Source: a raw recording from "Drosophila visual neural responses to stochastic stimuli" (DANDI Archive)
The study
The authors alter ion channel expression in single cell types of the fly's motion-detection circuit, and ask how the timing of excitatory and inhibitory inputs to the direction-selective T4 and T5 cells sets the speed tuning of motion detection. Tm3 is one of the excitatory inputs to T4.

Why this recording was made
It is one of many sessions imaging one cell type in flies with a channel knocked down; others use RNAi against the calcium channel cacophony. Here a living female fly has RNAi against the potassium channel slowpoke in Tm3. Two-photon imaging (930 nm) of Tm3 axons in the optic lobe; GCaMP6f brightens as calcium rises. One fluorescence panel, no labels. The session used visual stimuli, but what was shown in this clip, and when, is not stored. Excerpt of raw frames 10499-11278 of 11577, 4 averaged per frame: 195 frames, 0 to 59.69 s from clip start, assuming 13 Hz (a series header says 3 Hz, taken as an error). Smoothed by 1 px, fixed contrast, gamma 0.9, enlarged 2x; scale not recorded. The stored frames appear already motion-corrected, so black margins and jumps may occur; bleaching is uncorrected. Stripes or uniform flicker are probably stray stimulus light. The clip was not chosen for its content and may be uneventful.

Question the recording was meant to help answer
How does calcium in Tm3 axons vary over time during visual stimulation when slowpoke is knocked down in these cells?

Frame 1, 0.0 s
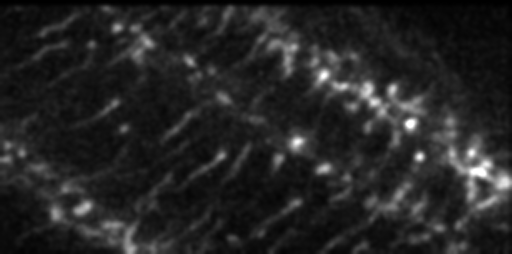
Tm3 neurons form a repeating array across the fly's optic lobe, and here their axons run as thin, parallel processes linking bands of brighter swellings, where the neurites branch and form synapses. The layered pattern fits the medulla, where Tm3 has wide branches in strata M1 and M5 and processes around M9 and M10, the level of T4 dendrites; each Tm3 sits loosely between columns, so a "column" here means a neighbouring group of Tm3 neurites (PMC5435463). Which band is which stratum cannot be settled from this frame.

From other work, a brightness increase hyperpolarizes the lamina neuron L1 and excites Tm3; the sign change needs a glutamate-gated chloride channel, but GABA-mediated inhibition and several synapses share the job (PMC6845231). Calcium then enters Tm3 terminals through voltage-gated channels and drives acetylcholine release onto T4 (PMC8891015). Slowpoke is a calcium-activated potassium channel that normally helps repolarize the membrane. Knocking it down could make calcium signals larger or longer and shift the timing of this excitation, although compensation by other channels could mask the effect.

At this moment GCaMP6f is brightest in compact swellings and branched arbors, especially along one outer band, while the connecting axons are dim. This probably reflects a mix of calcium level, indicator amount and how much neurite lies in the focal plane. A single frame cannot distinguish active terminals from resting ones.

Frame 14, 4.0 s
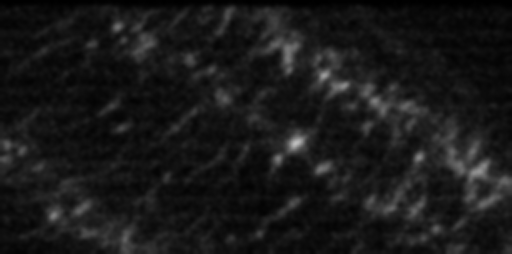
Tm3 calcium probably falls across nearly all columns as a bout of visual stimulation ends. For the first 3.4 s the stray light between neurites flickers irregularly, as a stochastic stimulus would make it, and GCaMP6f stays high, with outer-band swellings dimming and recovering together. From 3.7 s that light turns into steady fine stripes, as an unchanging screen might leave, and the fall begins. By 4.0 s the central outer arbors have lost about half their signal and the thin axons nearly as much, while the bright middle-layer swelling keeps about three quarters.

The simplest reading is that Tm3 loses the changing contrast that depolarizes it: voltage-gated calcium channels close in many columns at once, and GCaMP6f can dim within this time. Fine branches blur at 4.0 s, and the oval swelling just inside the outer band almost vanishes while its round neighbour persists, so a brief movement probably adds to the loss. But the same structures remain in the focal plane, so movement cannot account for most of it. What the screen showed is inferred from stray light, and nothing here can be assigned to slowpoke loss without control flies.

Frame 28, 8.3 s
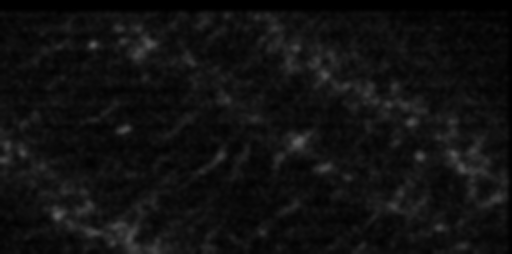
Tm3 calcium probably drops to a low level and stays there while the screen is unchanging. The outer arbors fall with a time constant of about 0.4 to 0.5 s, so most of the loss is over by 4.9 s, and GCaMP6f is then nearly flat through 8.3 s. The steady striped stray light lasts throughout, which supports an absence of changing contrast as the cause. A fall this quick shows no long calcium tail, although how fast Tm3 with normal slowpoke recovers is not known from this clip.

The low state is uneven. Central outer arbors keep about a fifth of their earlier signal, the middle-layer and round inner swellings about a third or more, and the opposite band about half, while two swellings beside the upper axons hardly change. High resting fluorescence, more indicator or weak responses could explain those that persist. The oval inner swelling alone recovers modestly near 6.8 s, probably a small local event or a slight focal shift.

Fine branches that blurred at 4.0 s are sharp again by 4.6 s yet dim, and the same plane stays in view, so lost calcium explains this period better than drifting focus.

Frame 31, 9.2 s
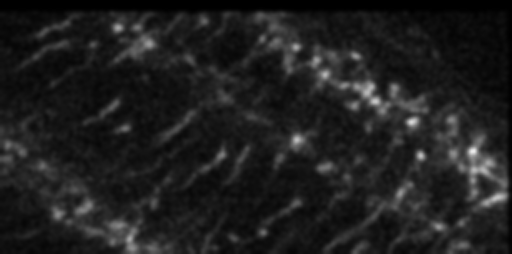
Tm3 calcium probably rises again across most columns, and it does so just as changing light returns. The steady stripes of stray light vanish by 8.9 s; GCaMP6f, still low at 8.6 s, climbs through 8.9 and 9.2 s. Compared with 8.3 s the central outer arbors gain about three and a half fold, the upper axons about threefold, and the middle-layer swelling and the opposite band about twofold.

A shared depolarization fits this timing: renewed contrast would open voltage-gated channels in many columns together, and GCaMP6f is fast enough to follow. Branches brighten in place within the same focal plane, so calcium entry explains the gain better than movement, although fine axons also look sharper because they are brighter. Two swellings beside the upper axons respond little: one stays level and the other gains modestly. They resemble the structures that stayed bright through the low period, so resting fluorescence or weak drive probably sets their signal.

The rise says nothing yet about slowpoke loss, because a matching response without the knockdown is needed.

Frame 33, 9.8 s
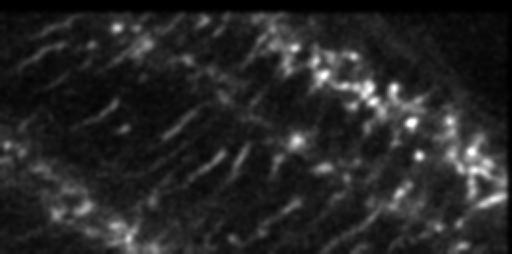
Tm3 calcium probably keeps climbing as stimulation continues, in every layer but by different amounts. Between 9.2 and 9.8 s the central outer arbors gain about 60%, upper outer arbors about 50%, the forked lower branch and the round inner swelling around 30%, and the middle-layer swelling about 25%. The opposite band gains some 10 to 25%, while the upper axons dip at 9.5 s and end level.

Further calcium entry under maintained contrast would do this, with GCaMP6f binding adding a short lag after the first steep step. Outer swellings brighten in place while the same plane stays in view, so a focal shift is a weak explanation. Tm3 compartments could differ in calcium entry, buffering or indicator amount, but the bands also contain neurites of different cells, so the layer difference cannot be assigned to one neuron.

Irregular stray light from the stimulus adds to the brightness from moment to moment, so small frame-to-frame steps should not be read as calcium. Slowpoke's part in the size or duration of this rise remains unknown without control flies.

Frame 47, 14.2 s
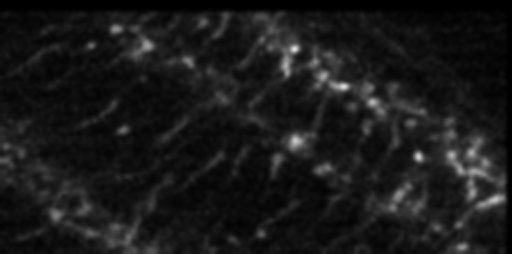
Tm3 calcium probably climbs further, holds high until 13.8 s, then falls across all layers. The upper outer arbors gain about half again by 12.3 s, while several swellings reach display white, hiding their true peak. By 14.2 s, within about 0.3 s, the central outer arbors lose a third of their signal, the opposite band and upper axons about 40%, and the middle-layer swelling about a quarter. The oval inner swelling drops by more than half, whereas its round neighbour loses only a fifth.

The irregular stray light of the plateau gives way to steady stripes at 13.8 s, just before the fall. The 4.0 s fall followed the same change, about 10 s earlier, so a repeating stimulus of roughly 5 s on and 5 s off is now likely. When the contrast stops, voltage-gated channels close and pumps clear calcium. Branches stay sharp and in place as they dim, which again favours calcium over movement.

The plateau lasts about as long as the irregular light, so stimulus duration explains its length without any need for slowpoke loss. Whether the knockdown changes its height is unknown.

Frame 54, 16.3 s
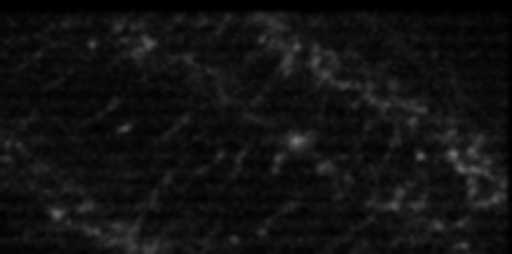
Tm3 calcium probably continues to fall toward rest across columns and layers while the screen stays unchanging. GCaMP6f dims quickly between 14.2 and 14.5 s, then more gradually to 16.3 s. The outer arbors and the lower fork decay with time constants of about 0.5 to 0.7 s, the middle-layer and round inner swellings more slowly, at about 1.2 s. The opposite band, already dimming by 14.2 s, falls in parallel with the outer arbors.

Arbors keep their shape and place and the striped stray light persists, so the end of visual drive, with channels closing and calcium being cleared, explains this better than movement. In other neurons GCaMP6f dims within a few hundred milliseconds once calcium clears, so the outer arbors leave room for only a short calcium tail. The slower swellings could hold residual calcium or clear it less easily, but they were close to display white beforehand, which makes their decay look later than it was. Slowpoke loss could slow repolarization, but an uncertain time base and no control flies leave that a guess.

The round inner swelling, which lagged at 14.2 s, has now lost more than half of its signal, so it fell later rather than being unresponsive.

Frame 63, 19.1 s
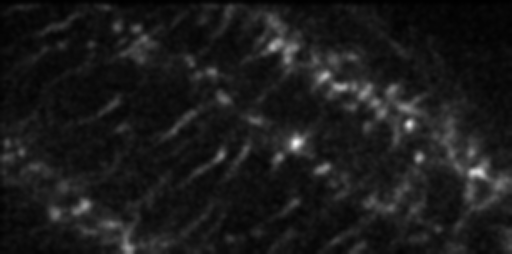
Tm3 calcium probably rises again across many columns, ending about 4 s of low signal. GCaMP6f hits its dimmest point near 17.2 s, stays weak through 18.2 s, recovers slightly in the middle-layer swelling and some axons by 18.5 s, then climbs by 18.8 s and steeply by 19.1 s. The oval and round inner swellings both return, and the middle-layer swelling and parts of the opposite band gain clearly too.

The steady striped stray light ends by 18.8 s, as it did at 8.9 s, so changing contrast has probably returned, depolarizing Tm3 and opening voltage-gated channels. Rises near 9 and 19 s and falls near 4 and 14 s set a cycle of about 10 s. Other Tm3 recordings from these experiments show the same alternation of stray light, which strengthens the case for a programmed stimulus.

A brief movement accompanies the onset: outlines blur near 18.5 s and the brain image shifts slightly before settling, while a swelling beside an axon fades. The view otherwise stays in the same plane, so movement affects details more than the rise itself, whose size still cannot be assigned to slowpoke loss.

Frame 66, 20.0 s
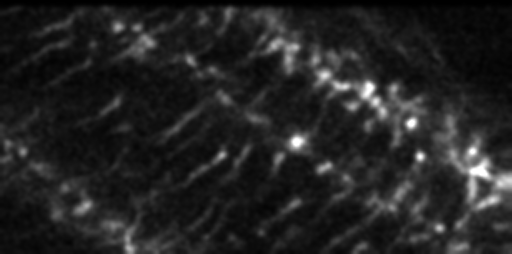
Tm3 calcium probably rises in a second step rather than climbing smoothly. GCaMP6f shows no shared gain from 19.1 to 19.7 s, and the oval swelling inside the outer band dims by about a third while its round neighbour keeps rising, before many columns brighten together within about 0.3 s. The forked branch at the lower end of that band gains most, by almost 80%, along with the oval swelling, which recovers; the middle-layer swelling was already near its ceiling. These structures brighten largely in place, which fits a renewed depolarization opening voltage-gated channels.

The stray light is irregular again, so the stimulus is probably running, and a stochastic pattern would drive Tm3 unevenly in time and across columns. The step itself cannot be matched to a particular brightness increase.

The uppermost outer arbors gain only about a third, and one swelling in the opposite band fades by 19.4 s and does not recover, so a small shift in focus may add to the difference between layers. The delay resembles the staged rise at 9.2 to 9.8 s, but slowpoke's contribution cannot be read from it.

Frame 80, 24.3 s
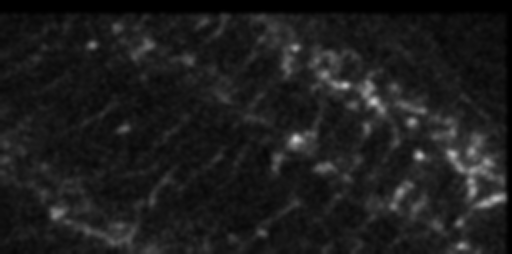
Tm3 calcium probably stays high for about 4 s and then falls across most columns. GCaMP6f fluctuates with the irregular stray light but is still high at 23.7 s; it drops in two steps, at 24.0 and 24.3 s, leaving the central outer arbors at about half. The oval inner swelling again loses more than its round neighbour, as at 14.2 s.

This third fall comes about 10 s after the second, as the stimulus cycle predicts. The light is different this time: from 24.0 s it is bright and steady, without the fine stripes that marked the earlier low periods, so the screen has probably gone to another unchanging state. In other work Tm3 responds transiently to brightness steps (PMC12672718), so a steady bright screen would not keep it active, and the plateau before it probably reflects continuing contrast changes rather than one lasting depolarization. Slowpoke loss is not needed to explain a plateau as long as the stimulus.

A thin branch and swelling in the opposite band and a small upper swelling stand out more as their surroundings dim. The plane in view hardly changes, so movement explains little of this loss.

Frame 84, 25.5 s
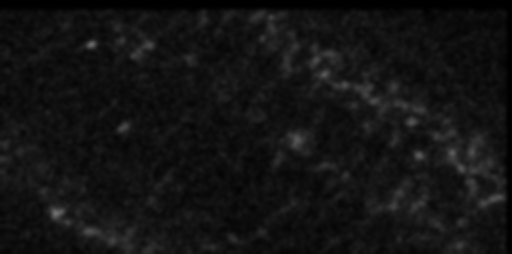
Tm3 calcium probably keeps falling toward rest, as after the drop at 14.2 s: fast first, then slower. GCaMP6f loses much of its signal by 24.6 s and declines more gradually to 25.5 s, in the outer arbors, round inner swelling, middle-layer swelling and thick lower branch together. Most shapes stay in place, so the simplest reading is that depolarization has ended, voltage-gated channels are closing and pumps are clearing calcium. The slower tail could reflect residual calcium, GCaMP6f unbinding or incomplete repolarization; only the last would point toward slowpoke.

Two compact swellings beside the upper axons and one in the opposite band hold much of their signal while the connecting axons almost disappear. This argues against a uniform loss of excitation light; those swellings probably have high resting fluorescence or weak responses. The oval inner swelling fades by 25.2 s but partly returns while nearby branches keep dimming, so small focal shifts probably still affect individual structures.

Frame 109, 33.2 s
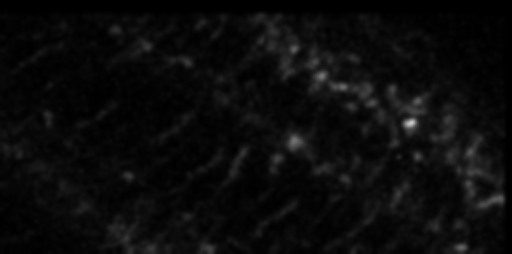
The Tm3 array probably loses its visual stimulus here: between 25.5 and 25.8 s the stray light between neurites drops about fivefold and does not return, as if the screen had been switched off. Tm3 signal then reaches its lowest level, from about 26.2 to 29 s. Low calcium in the dark fits this, but the focal plane shifts at the same moment, when swellings beside the upper axons and in the opposite band disappear and others emerge, so this baseline cannot be compared directly with the earlier ones.

Activity then returns locally. GCaMP6f brightens briefly in upper outer arbors at 29.5 s, in the oval inner swelling at 29.8 s, in a lower axon at 30.8 s, and in the middle-layer swelling by 32.0 s. By 33.2 s the oval swelling has doubled within about 0.3 s and much of the outer band and the middle-layer swelling brighten in place, while the round inner swelling changes little.

With no stimulus light detectable, these local depolarizations are probably spontaneous, or driven by light that does not reach the detector. Slow movement back toward the earlier plane may exaggerate them. They are not a delayed stimulus cycle, and slowpoke's contribution remains unresolved.

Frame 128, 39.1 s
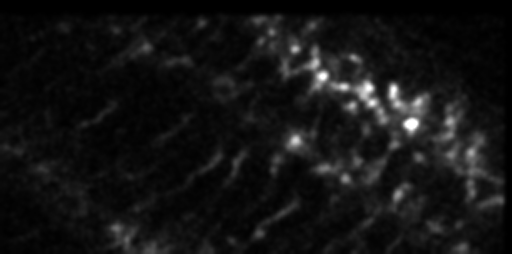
Tm3 columns probably become active in separate episodes, without detectable stimulus light. The oval inner swelling nears display white from 33.8 to 34.8 s as the central outer arbors and the middle-layer swelling rise modestly; they fade by 35.7 s. At 36.0 s one upper arbor more than doubles, and two swellings beside the upper axons brighten from 36.6 to 37.2 s. Then many columns rise steeply between 38.2 and 39.1 s: the central outer arbors triple, the oval swelling more than doubles, and the middle-layer swelling, fork and several axons gain less, while the opposite band changes little.

Most bright structures stay in place and the spaces between them remain dark, so depolarization and calcium entry explain these rises better than stray light. Neighbouring groups firing apart in time would fit spontaneous or internally driven activity, perhaps linked to the fly's own movement; nothing in the clip reports the cause.

The focal plane creeps partway back toward its earlier position from 33 to 36 s, then slips and returns with the late rise. The upper swellings, visible throughout the first 25 s, therefore probably reappear partly through focus. Slowpoke's role remains unknown.

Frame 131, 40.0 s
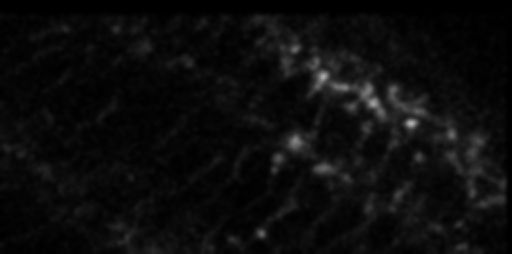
Tm3 calcium probably peaks briefly and then falls across most columns, instead of holding a plateau as it did while stimulus light flickered. GCaMP6f edges up in the outer-band swellings at 39.4 s. The opposite band and upper axons have dimmed by 39.7 s, and by 40.0 s the central outer arbors have lost almost half of their 39.7 s signal, while the oval inner swelling loses a third. Most of these structures keep their shape and place, so the end of a short depolarization, with voltage-gated channels closing and calcium being cleared, explains much of the loss.

Losing about half the signal in 0.3 s approaches the speed limit of GCaMP6f, so Tm3 with slowpoke knocked down can still shut its calcium signal off quickly. That gives no support to a general prolongation, though a milder slowing could be missed without control flies. No stimulus light changes here, so the ending is set by something other than the screen, as far as the clip shows.

Focus contributes: a ring-shaped process disappears and new fine axons emerge as the brain shifts slightly.

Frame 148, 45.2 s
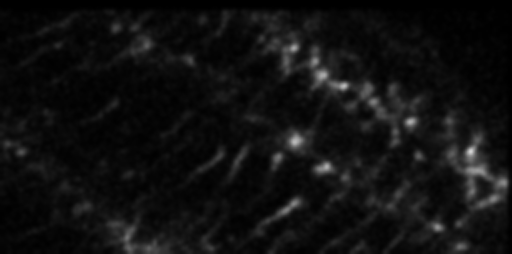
Tm3 calcium probably falls further, stays low for about 4 s, then rises together across many columns. GCaMP6f drops again by 40.3 s and remains weak in the outer arbors through 44.3 s. The middle-layer swelling leads the return, brightening by 44.6 and 44.9 s with the fork at the lower end of the outer band and a lower axon; by 45.2 s the central outer band and oval inner swelling have also brightened. The fork was already visible but dim, and the spaces between neurites stay dark, so depolarization and calcium entry explain its gain better than a focal shift or stray light alone.

The low period is not silent everywhere. The middle-layer swelling flares at 43.4 s together with the deeper, round inner swelling while the oval one fades, and the lower end of the opposite band stays relatively bright. A partial return toward the earlier focal plane at that moment probably adds to this mismatch.

This rise follows the last by only about 6 s, and no stimulus light is detectable, so an internal rhythm or the fly's behavioural state is at least as likely a cause as vision. Slowpoke's effect remains unknown.

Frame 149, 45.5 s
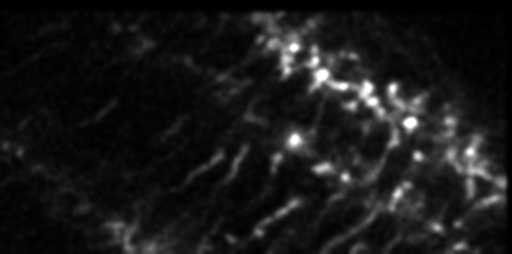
Tm3 calcium probably surges in the upper and central outer band, making this rise steeper than the one by 45.2 s. Within about 0.3 s GCaMP6f more than doubles in the outer arbors and the round inner swelling, and rises by half in the oval and middle-layer swellings, with little change in position, while the spaces between neurites stay dark. Depolarization opening voltage-gated channels fits this speed and pattern. The brightest swellings again reach display white, so their peak cannot be judged.

The forked lower branch, which was ahead at 45.2 s, gains only about a quarter more. At 20.0 s the lower end instead gained most in the second step, so the order is not fixed by anatomy. Activity spreading between neighbouring Tm3 columns, or a shared input reaching them at different times, could explain it; with no stimulus light detectable, a pattern moving across the screen is less likely.

Focus does change: a continuous process emerges from the outer arbors toward the deeper axons, and an upper arbor dims, while the opposite band stays level. The uneven gain therefore cannot be assigned to calcium alone, or to slowpoke loss.

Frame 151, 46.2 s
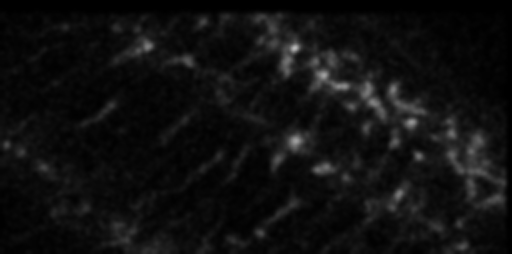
Tm3 calcium probably falls across most columns after another brief peak. GCaMP6f dims slightly in the outer-band swellings by 45.8 s, while the oval and middle-layer swellings hold and the lower axons already lose a third. By 46.2 s the outer arbors, both inner swellings, the middle-layer swelling and the forked lower branch have all dropped steeply, by about half in many, mostly in place. The end of a short depolarization, with voltage-gated channels closing and calcium being cleared, fits this. As at 40.0 s, the quick fall gives no sign that slowpoke loss always prolongs Tm3 calcium, though without control flies a milder slowing could be missed.

An upper arbor doubles and the upper axons brighten while the rest dim. That could be a small separate depolarization of the upper columns.

Focus also shifts partway toward its position in the first 25 s, reaching it most closely at 46.2 s, after the peak has passed. The brightest moment and the focal shift therefore do not coincide, so movement, perhaps when the fly moved, colours this event without creating it.

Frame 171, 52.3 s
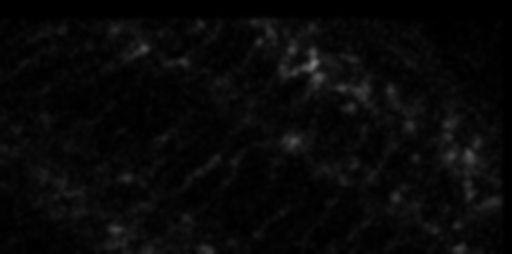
Tm3 columns probably depolarize in turn here rather than all together. After GCaMP6f falls almost everywhere by 47.1 s, an upper arbor, its axons and the adjoining opposite band brighten from 47.7 s and peak near 48.0 to 48.3 s, the arbor more strongly than at any time during stimulation, while the central outer band stays weak. Those columns then dim as the outer band and forked lower branch rise by 49.2 s. By 50.2 s the central outer arbors and the middle-layer swelling peak, with the oval and round inner swellings and lower axons near their highest, before most fall by 51.4 s.

Axons and terminals brightening together suggest calcium entry in neighbouring columns. No stimulus light is detectable, so activity passing between columns, or spontaneous drive from their inputs, is as plausible as a visual pattern.

Focus is involved as well. The plane swings toward its early position by 48.0 to 48.6 s, and two swellings beside the upper axons peak then, slightly after the axons; they were visible at rest in that plane, so much of their change is probably focus. The outer band rises afterward, as the plane moves back. Slowpoke's effect remains unresolved.

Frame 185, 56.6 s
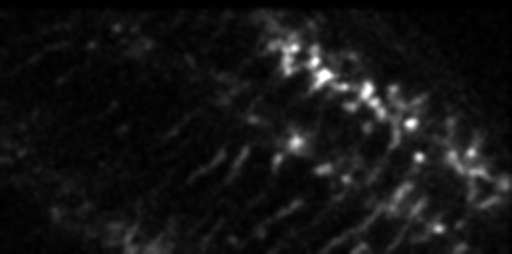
Tm3 columns probably depolarize in sequence again. GCaMP6f stays low through 54.5 s, apart from a brief flare of the oval inner swelling at 53.5 s. The upper axons and adjoining opposite band peak at 54.8 s and their arbor at 55.1 s, joined by the uppermost outer arbors; the axons have faded by 55.7 s. The oval swelling and lower fork rise slightly by 56.0 s, and by 56.6 s the central outer band, middle-layer swelling, both inner swellings and the lower axons surge.

Several layers of the same columns rising together fits local depolarization opening voltage-gated channels, as at 48.0 to 50.2 s. No stimulus light is detectable, so the order does not by itself show visual drive, and a single steady sweep fits poorly because the lower end stirs before the centre.

The focal plane shifts toward its early position just as the upper columns brighten at 54.8 s, which probably brings their two swellings back into view, then stays steady. The fading of the upper axons and the central surge both happen in that steady plane, so they are better evidence of calcium. The axons' decay within about 0.9 s shows no obvious prolongation, but slowpoke's effect needs controls.

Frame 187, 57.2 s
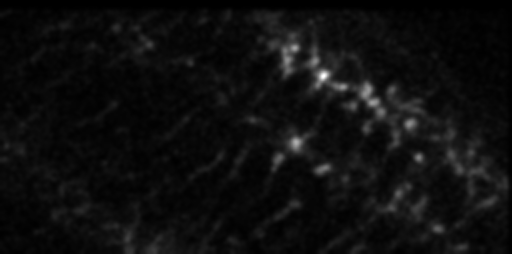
Tm3 calcium probably falls column by column, in roughly the order it rose. The lower columns, whose fork stirred first by 56.0 s, dim first: by 56.9 s GCaMP6f weakens by about a third in the fork and a quarter in the round inner swelling, and some lower axons fade, while the central outer band stays at its peak. By 57.2 s the central arbors and the oval inner swelling lose about half their signal, mostly in place. Depolarization easing at different times across the array, with voltage-gated channels closing and calcium being cleared, would fit. A loss of half within about 0.3 s again shows no obvious prolongation from slowpoke loss, though controls are needed.

The middle-layer swelling and its oval neighbour in that layer fade less, perhaps through slower clearance or higher resting fluorescence. A thin neurite now links the middle-layer swelling toward the outer band, so both may belong to one cell. The focal plane is nearly steady over these frames, so movement probably contributes little to the main fall, and no change in stimulus light accompanies it.

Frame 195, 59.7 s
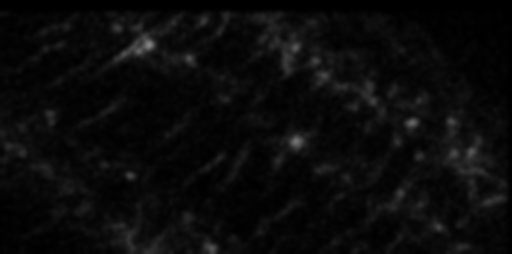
Tm3 calcium probably rebounds in the central columns, falls, and then rises in the upper ones. By 57.5 s GCaMP6f brightens again in the central outer band, oval inner swelling, middle-layer swelling and nearby axons, so the depolarization had only dipped. As the centre fades by 58.2 s, outer arbors at the far lower end brighten in place, which fits depolarization reaching neighbouring columns at different times. Most columns dim by 58.5 s and remain low through 59.4 s, while the middle-layer swelling keeps relatively more signal.

By 59.7 s an upper axon and its arbor brighten after a faint start at 59.4 s. This resembles the upper-column activity at 48.0 and 55.1 s, at uneven intervals and with no stimulus light detectable, so spontaneous or behaviour-linked activity is at least as likely as a visual cause. However, small swellings emerge near the opposite band as the focal plane slides back, so changing focus may add to it.

The clip shows that Tm3 calcium can rise and fall quickly, but whether slowpoke loss slows it remains unknown without controls.

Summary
Tm3 neurons form a repeating array, with thin axons linking synaptic swellings in several layers. Known work indicates that brightness increases depolarize Tm3, so calcium enters through voltage-gated channels and drives acetylcholine release onto T4. GCaMP6f reports that calcium here.

For the first 25 s Tm3 calcium probably follows a visual stimulus with a cycle of about 10 s. Signal is high while stray light flickers irregularly (0 to 3.4, 9 to 13.8 and 19 to 23.7 s) and low while that light is steady and striped (about 4 to 8.6 and 14 to 18.5 s). It falls again from 24.0 s, under bright steady light. The focal plane hardly changes over this time. Between 25.5 and 25.8 s the stray light disappears, as if the screen went dark, and the plane shifts. In the remaining 34 s, without detectable stimulus light, Tm3 shows a weak rise at 33 to 35 s, brief peaks at 39.4 and 45.5 s, and neighbouring columns active in turn: upper at 48.0 s and centre at 50.2 s, upper at 55 s and centre at 56.6 s, then upper at 59.7 s. Movement mixes with this later activity.

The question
The movie answers this partly. With slowpoke RNAi, Tm3 calcium still rises within a second when changing light returns, lasts about as long as that light (near 5 s), and in outer arbors falls with a time constant of roughly 0.4 to 0.8 s when it stops. Later events can lose about half their signal within 0.3 s (40.0 and 57.2 s). Nothing here suggests that calcium is always prolonged. The stimulus is inferred from stray light, its content is unknown, the time base is assumed, some peaks reach display white, and no fly without RNAi was available, so the movie cannot show what slowpoke loss changed.

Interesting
1. Tm3 activity changes from plateaus shared by many columns to brief peaks and column sequences, and the change follows the loss of stimulus light. The later activity is probably spontaneous or tied to the fly's behaviour. Confidence is high that the light disappeared, low about what drives the later events. Test: recover stimulus logs, and record darkness with walking tracked in control and knockdown flies.

2. Outer-band arbors change more than the opposite band: about three and a half fold against twofold between 8.3 and 9.2 s, in one steady plane. Tm3 compartments may differ in calcium entry or buffering, but resting fluorescence or different cells could mimic this. Confidence is moderate for the difference, low for its cause. Test: volumetric imaging of single Tm3 cells with a calcium-insensitive red marker.

3. Two swellings beside the upper axons stay bright through the low periods and at 25.5 s, vanish when the plane shifts by 26.5 s, and return near 48 and 55 s as it swings back. They probably have high resting fluorescence, so they mark focus better than activity. Confidence is moderate. Test: compare them with the red marker and lifetime-based calcium imaging in control and knockdown flies.

